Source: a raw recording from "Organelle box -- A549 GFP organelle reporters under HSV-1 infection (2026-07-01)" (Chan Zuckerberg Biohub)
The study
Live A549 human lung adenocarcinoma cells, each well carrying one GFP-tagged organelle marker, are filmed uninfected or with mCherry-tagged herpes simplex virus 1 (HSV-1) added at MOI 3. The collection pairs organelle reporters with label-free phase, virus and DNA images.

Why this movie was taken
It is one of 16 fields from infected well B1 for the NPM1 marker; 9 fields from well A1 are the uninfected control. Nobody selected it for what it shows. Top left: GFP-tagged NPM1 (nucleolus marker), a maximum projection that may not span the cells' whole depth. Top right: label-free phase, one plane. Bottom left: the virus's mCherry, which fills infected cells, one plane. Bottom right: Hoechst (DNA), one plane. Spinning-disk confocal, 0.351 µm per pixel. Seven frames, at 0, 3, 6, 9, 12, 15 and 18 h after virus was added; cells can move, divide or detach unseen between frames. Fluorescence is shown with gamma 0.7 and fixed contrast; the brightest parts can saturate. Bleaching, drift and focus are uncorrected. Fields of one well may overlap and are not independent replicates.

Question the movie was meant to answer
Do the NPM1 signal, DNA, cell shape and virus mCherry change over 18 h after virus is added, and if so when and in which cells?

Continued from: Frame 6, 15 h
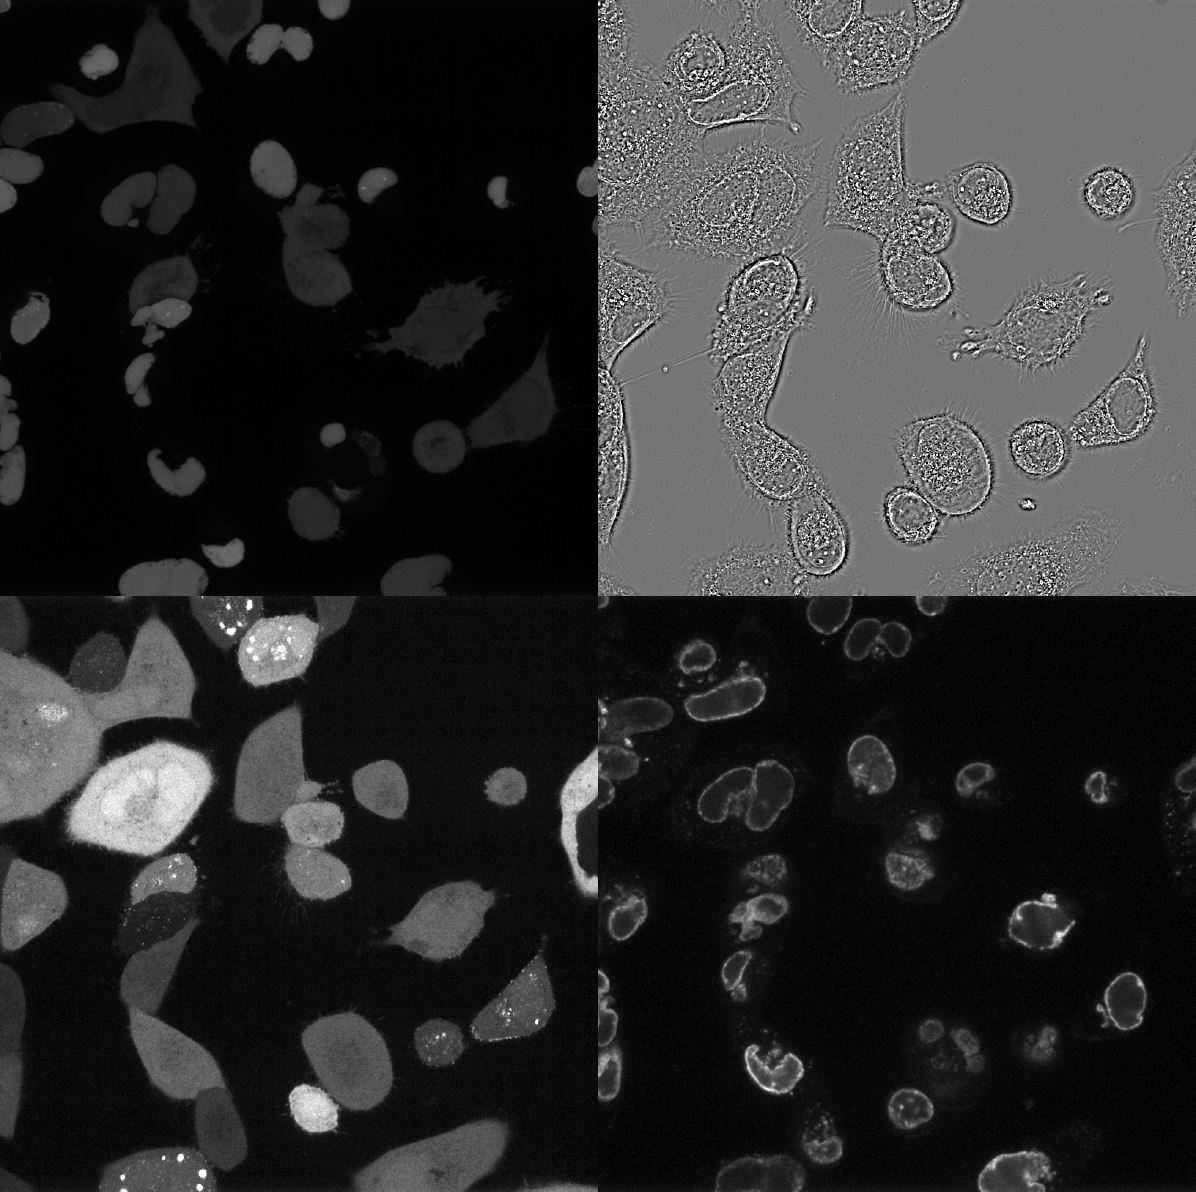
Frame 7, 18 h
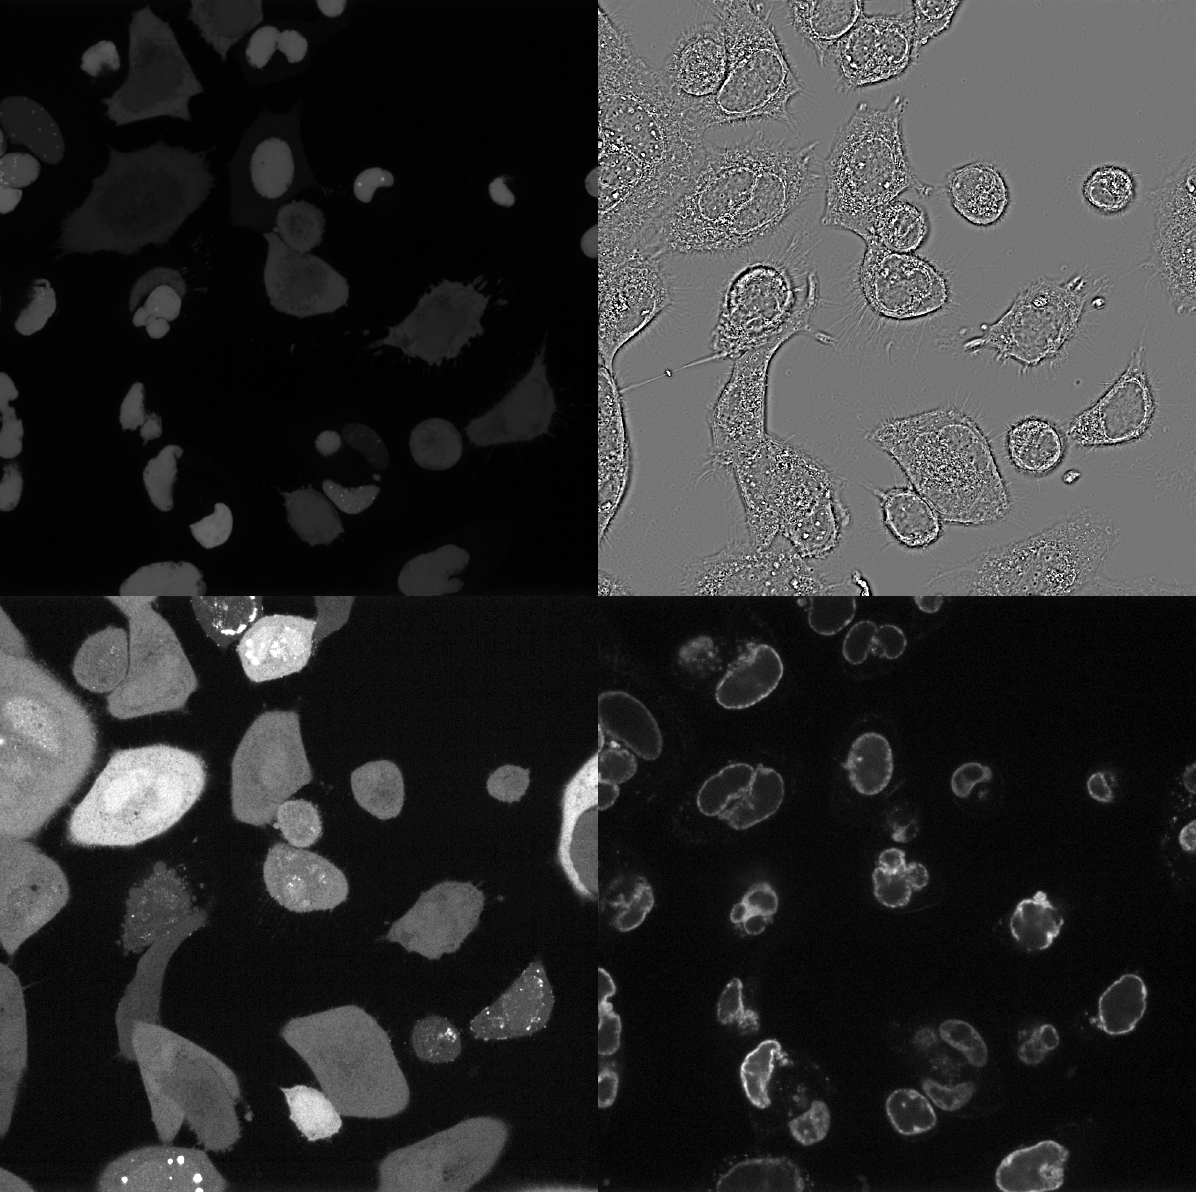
Nuclear confinement of NPM1 has now failed in the large, intensely mCherry-positive cell too. Its two nuclei kept NPM1 at 15 h, but the protein now fills the whole cell at a lower level, as redistribution predicts, with the nuclei at about 0.7 of the cytoplasm. mCherry was already intense when that cytoplasm looked dark, so bleed-through is unlikely. Both chromatin rims persist, again suggesting envelope leakage or failed import. The upper central cell probably shows an earlier stage: NPM1 is still concentrated in the nucleus, but now appears faintly in its cytoplasm. The binucleate cell above it shows the same faint start although its mCherry is about as bright as the large cell's.

The lower central cell has respread slightly, and its Hoechst forms several rimmed lobes, so it is not clearly dying. The large rounded multinucleated cell has also flattened, so rounding is reversible even during infection.

Most cells remain attached and retain mCherry, with no widespread lysis. Several nuclei still hold NPM1, so across the field nucleolar dispersal generally comes before leakage, at different times in each cell. In two uninfected fields nucleoli are still bright at 18 h, chromatin has no rims, and cytoplasmic NPM1 appears only in a few scattered cells, some of them dividing, which supports infection as the cause within the limit of one well per condition.

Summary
HSV-1 takes over the nucleus, where it transcribes and copies its genome, and these A549 nuclei lost their normal organisation in a recurring order. At 0 h most held bright, NPM1-rich nucleoli and no cell showed mCherry. By 3 h nucleoli had become lacy or dim, consistent with weakened granular-component interactions. At 6 h mCherry became clear in about five cells, and the elongated cell and two compact ones already had Hoechst-poor domains with chromatin squeezed to the edge, probably around viral replication compartments. By 9 h most cells expressed mCherry, many nuclei had chromatin rims, and NPM1 filled their interiors almost evenly. From 12 h the elongated and fragmented cells, then about seven more by 15 h and the large bright cell by 18 h, lost nuclear confinement of NPM1. These cells kept their mCherry and many kept chromatin rims, suggesting altered nuclear transport or a leaking envelope before gross plasma-membrane rupture. Cells also retracted and rounded, but some respread.

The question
Yes, all four features change. NPM1 is leaving nucleoli in most nuclei by 3 h, before clear mCherry, and enters the cytoplasm of a growing subset from 12 to 18 h. mCherry appears in a few cells at 6 h, in about 20 of 26 nuclei by 9 h and in all by 12 to 15 h, then rises unevenly. Hoechst rims appear at 6 h, are common at 9 h and persist to 18 h. Retraction is widespread by 6 h, including in cells without clear mCherry. Two uninfected fields show none of this: nucleoli keep their contrast for 18 h, chromatin forms no rims, mCherry stays at background, and the cells spread, divide and rise from roughly 20 to nearly 40 nuclei per field, while this field stays near 20 to 25. A second infected field repeats the NPM1, mCherry and Hoechst sequence, with nucleoli lost somewhat later. Light and Hoechst are therefore unlikely causes, even of the 3 h change. What remains open is whether the earliest change needs viral gene expression in that same cell, since there is one well per condition and 3 h gaps blur the order.

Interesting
1. NPM1 becomes weaker in the nucleus than in the cytoplasm of several leaky cells, although chromatin rims persist: about 0.7 in the elongated cell at 12 h, rising towards 0.9 by 15 h, and 0.6 to 0.8 in the branched and large bright cells. Simple leakage should tend towards equal levels, so failed import, export or cytoplasmic retention may contribute. mCherry is not reduced in the same nuclei, so they do not simply exclude protein. The redistribution is clear; its cause is uncertain, and projection through differing cell thickness could mislead. Test with z-stacks, an import reporter, a lamin marker and an export inhibitor.

2. Loss of confinement doesn't follow mCherry level: at 15 h a compact cell and the large cell had nearly equal, very bright mCherry, yet only the compact one had released NPM1, as had several dimmer cells. Time since infection or individual envelope resilience might set the timing. I'm fairly confident of the mismatch, but from few cells. Test by tracking many cells every few minutes from first mCherry.

3. mCherry puncta lie largely within the chromatin rim at 9 h, and in some cells give way to fewer, larger round bodies by 15 h, several of them at the nuclear edge over NPM1-free holes. This suggests intranuclear bodies of viral protein that fuse or grow, rather than lysosomes. The nuclear location is fairly certain, coarsening is clear in only some cells, and identity is unknown. Tagged HSV-1 capsid protein forms nuclear aggregates in other work (PMC3432071). Test with a capsid marker, z-stacks and photobleaching.

